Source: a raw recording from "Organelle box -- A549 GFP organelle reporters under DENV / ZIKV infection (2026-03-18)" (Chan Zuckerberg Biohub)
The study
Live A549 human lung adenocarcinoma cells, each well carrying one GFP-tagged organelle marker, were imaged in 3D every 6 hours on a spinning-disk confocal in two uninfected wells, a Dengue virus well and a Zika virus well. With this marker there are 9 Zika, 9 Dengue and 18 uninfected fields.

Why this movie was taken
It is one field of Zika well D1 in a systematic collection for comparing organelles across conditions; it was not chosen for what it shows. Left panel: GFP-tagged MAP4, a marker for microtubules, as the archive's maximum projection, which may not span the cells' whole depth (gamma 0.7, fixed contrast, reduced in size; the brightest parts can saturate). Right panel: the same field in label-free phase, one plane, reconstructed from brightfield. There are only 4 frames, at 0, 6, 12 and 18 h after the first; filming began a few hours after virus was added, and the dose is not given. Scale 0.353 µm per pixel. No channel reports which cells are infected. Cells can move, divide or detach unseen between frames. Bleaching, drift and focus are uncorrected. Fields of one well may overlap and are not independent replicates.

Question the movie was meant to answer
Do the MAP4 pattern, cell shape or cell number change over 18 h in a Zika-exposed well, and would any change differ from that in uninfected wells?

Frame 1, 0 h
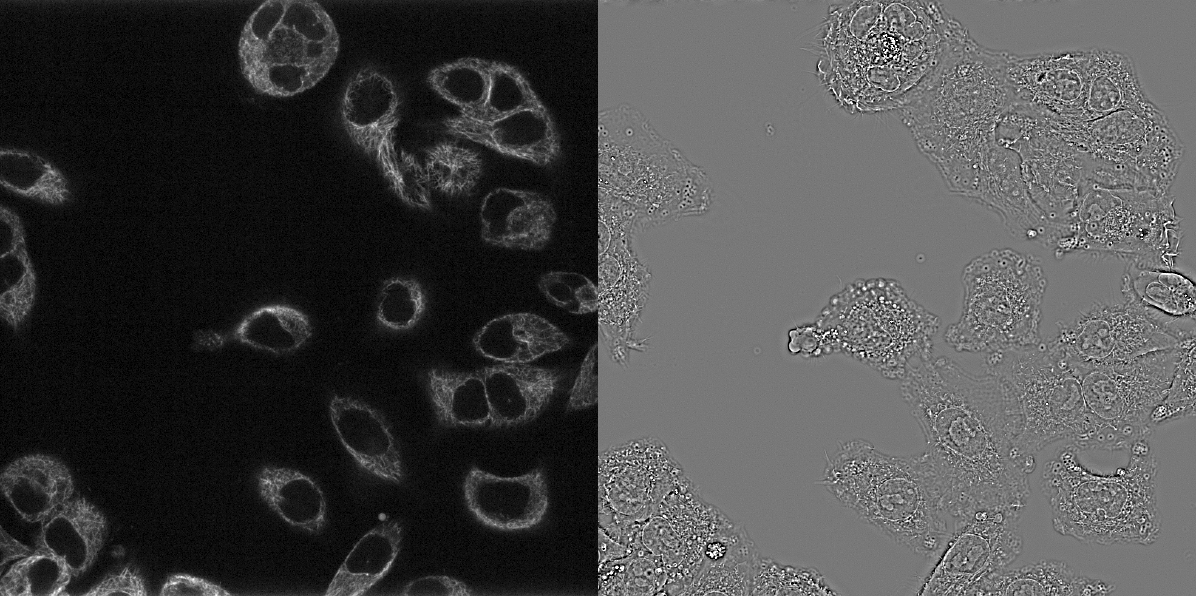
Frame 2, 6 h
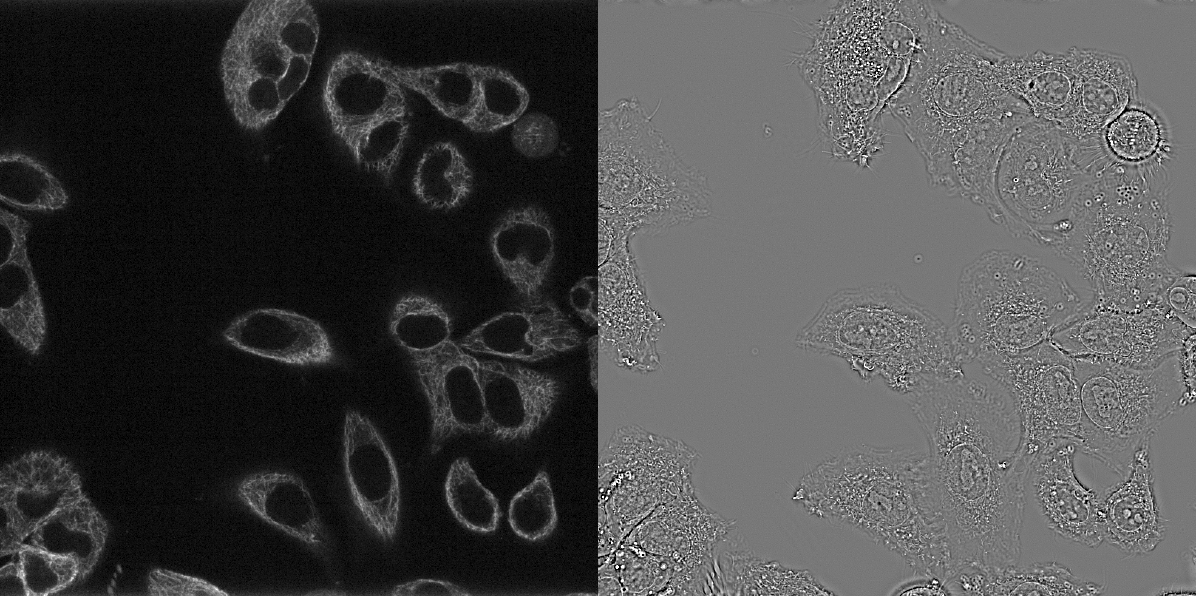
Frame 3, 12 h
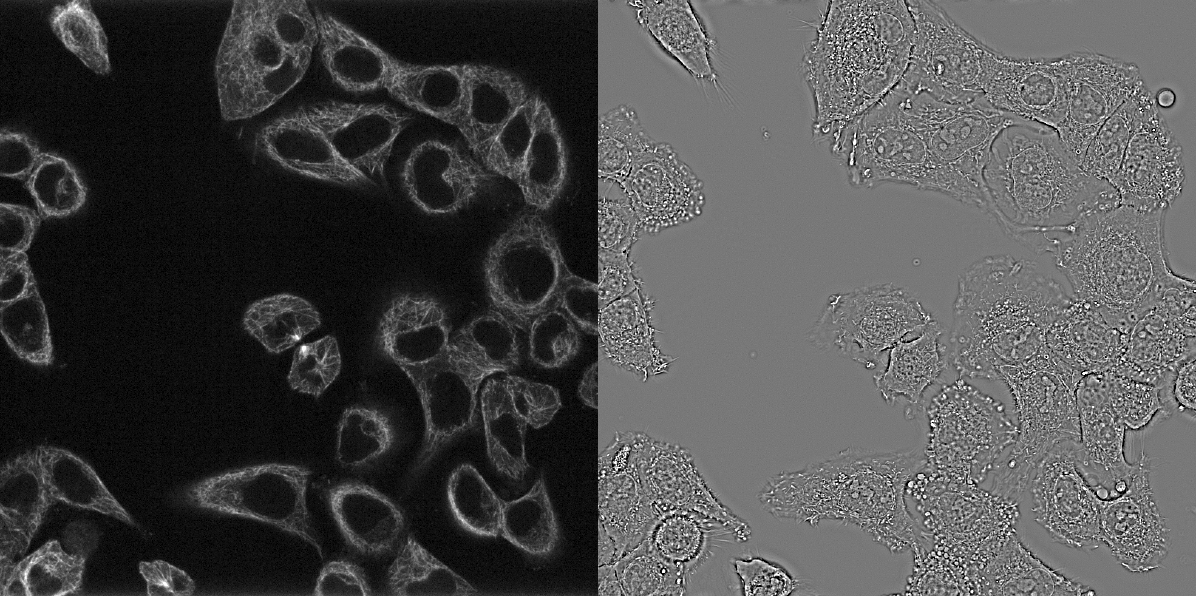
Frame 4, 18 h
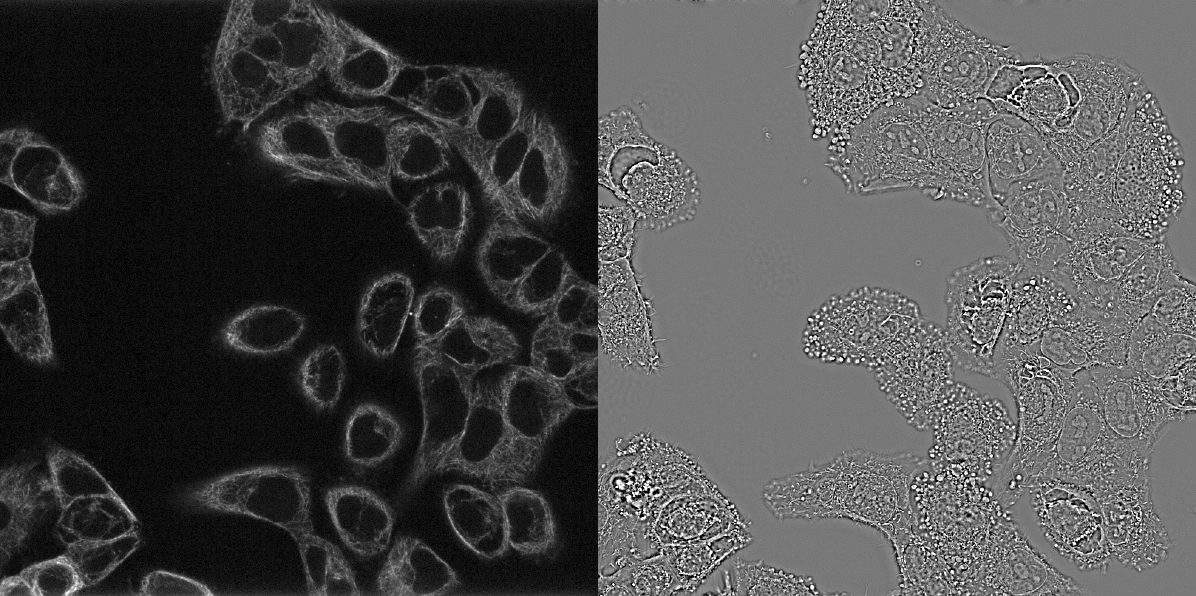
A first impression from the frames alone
Probable sister cells differ in vacuolation. The frames show two small mirror-image cells at 6 h that stay almost in place, side by side, through 12 and 18 h. At 18 h the phase image shows sharp-edged, smooth compartments in the sister nearer the field centre, while the other looks ordinary. If they are sisters, they share genotype, birth time, well and neighbourhood, so a simple well-wide stress or focus effect is a poor explanation. My inference is that the trigger acted after division (infection or replication crossing a threshold in one sister), or that viral or endosomal material was inherited unequally. Chance differences in membrane swelling between genetically identical cells could also do it. The notes mention vacuoles at the lower right but do not link them to this pair.

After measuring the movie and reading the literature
One probable sister cell vacuolated before the other
In a Zika-exposed well, two lung cells that are probably sisters both lacked large clear compartments at 12 h, but at 18 h one had them around its nucleus and the other did not; such swelling is already known for Zika, and a short difference in timing is enough to explain the mismatch.

What cannot be tested comes first. Parentage was not filmed, no channel shows infection, and the film ends at the frame where the mismatch appears, so whether the second cell follows is unknown. No blinded count was made, and an automatic vacuole counter failed.

What is seen, in one pair: a cup-shaped A549 cell with one nucleus at 0 h is replaced at 6 h by two smaller mirror-image cells with debris at the same horn tips. Their areas, 2040 and 1810 px against 3089 px, fit a division. At 12 h both lack large compartments and have similar areas and edge content, though MAP4 variation and phase contrast already differ slightly. At 18 h the left cell has crescents around its nucleus that match MAP4-empty spaces; the right does not. Elongated edge is 499 against 225 px, but overall phase contrast differs little (SD 56.0 against 52.2) and rises in both cells. The difference is clear in shape and graded in contrast.

Large perinuclear vacuoles are present by eye at 18 h in 3 of 3 Zika fields and in 0 of 1 Dengue and 0 of 2 uninfected fields. All three Zika fields are one well, so this is an association with that well. An edge index is higher at 18 h in every Zika field than in every control under five settings, but early control frames, which contain rounded cells, sometimes reach the lowest Zika value, so the index alone is not proof.

The GFP is a projection that may not span the cell, and the phase is one plane. Agreement of the two makes the left cell's vacuoles unlikely to come from projection or excerpting; small vacuoles elsewhere in the right cell could be missed.

The mismatch needs no inheritance or post-division trigger. Sharp vacuoles are scarce at 12 h and, by eye, present in roughly 6-8 of about 40 cells at 18 h. A clear neighbour is common, and a lag of hours or less would look like this. Five candidate pairs give 2 both clear, 1 both vacuolated unequally and 2 discordant, including this one, which supports neither concordance nor its absence. The first reader's case against a well-wide cause does not hold: a shared exposure with variable onset gives the same picture.

Zika vacuolation is known; the nearest paper opened is a review describing ER-derived vacuoles by time-lapse (PMC6971992). No sister-cell comparison turned up in a limited search. What is new is one unproven discordant pair.

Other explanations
(a) Only one sister infected, or infected after division: about 15%; no infection channel; not excluded. (b) Unequal inheritance of viral or endosomal material: about 5%; no evidence for it and no test possible. (c) Not sisters: about 7%; retained horns, debris and areas argue against, but no mitosis was seen. (d) Plane artefact: about 3% for the vacuoles in the left cell, since the MAP4 projection has matching voids; higher for the word 'ordinary' in the right cell, since phase is one plane and the GFP projection may not span the cell. (e) Well effect unrelated to virus: cannot be separated, because all Zika fields are well D1; it would still leave onset spread as the reason for the mismatch.

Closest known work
Nearest opened: PMC6971992 (passages read), a review of Zika and ER that reports time-lapse and electron microscopy of ER-derived vacuoles ending in paraptosis-like death. Same: large cytoplasmic vacuoles. Differs: no sister pairs in the passages read. Its source, Monel et al. 2017 (PMC5470047), was tried but is not in the open collection. PMC9555206 (passages read): 217 of 247 (88%) infected neural progenitors vacuole positive, so infected cells need not all be vacuolated. PMC7508361 (passages read): vacuolation in myoblasts. PMC13288479 (passages read): Zika in A549, microtubule cage round nucleus and replication vesicles; no sister comparison in the passages returned. PMC5850402 (passages read): individual infected A549 cells tracked live; no sister comparison in the passages returned. PMC11496782 (passages read): label-free imaging of Japanese encephalitis virus infection. PMC6418128 (abstract only): sisters correlate in transcription, no virus. Left as new: only one unproven pair with discordant vacuolation.

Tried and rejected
Elongated-edge index: per 10,000 cell px, 0 to 18 h, Zika 142 to 388, 132 to 483, 161 to 553; Dengue 328 to 210; uninfected 216 to 111 and 198 to 152. At 18 h every Zika field exceeds every control at all five settings. Against it: Zika fields started lower, which inflates fold rise, and earlier control frames reach the Zika range (setting 15/25: Dengue 12 h 257 vs main Zika 18 h 250; setting 20/18: Dengue 0 h 176 and uninfected 6 h 166 vs 160; setting 25/12: uninfected 6 h 140 and Dengue 12 h 138 vs 134). Rounded cells and borders are present in those frames, so the index is not specific to vacuoles.
Smooth-compartment detector run for this revision: hits at 18 h at ring 45, Zika 36, 20, 27; Dengue 12; uninfected 2, 4. Overlay shows hits on nuclei and granules and misses of obvious crescents, so it failed as a vacuole counter. At ring 55 Zika 3, 2, 7 against Dengue 1 and uninfected 0, 0.
Sister concordance: 5 candidate pairs by eye, no statistic. The four-cell cluster in ZIKV_3 was left out as ambiguous.

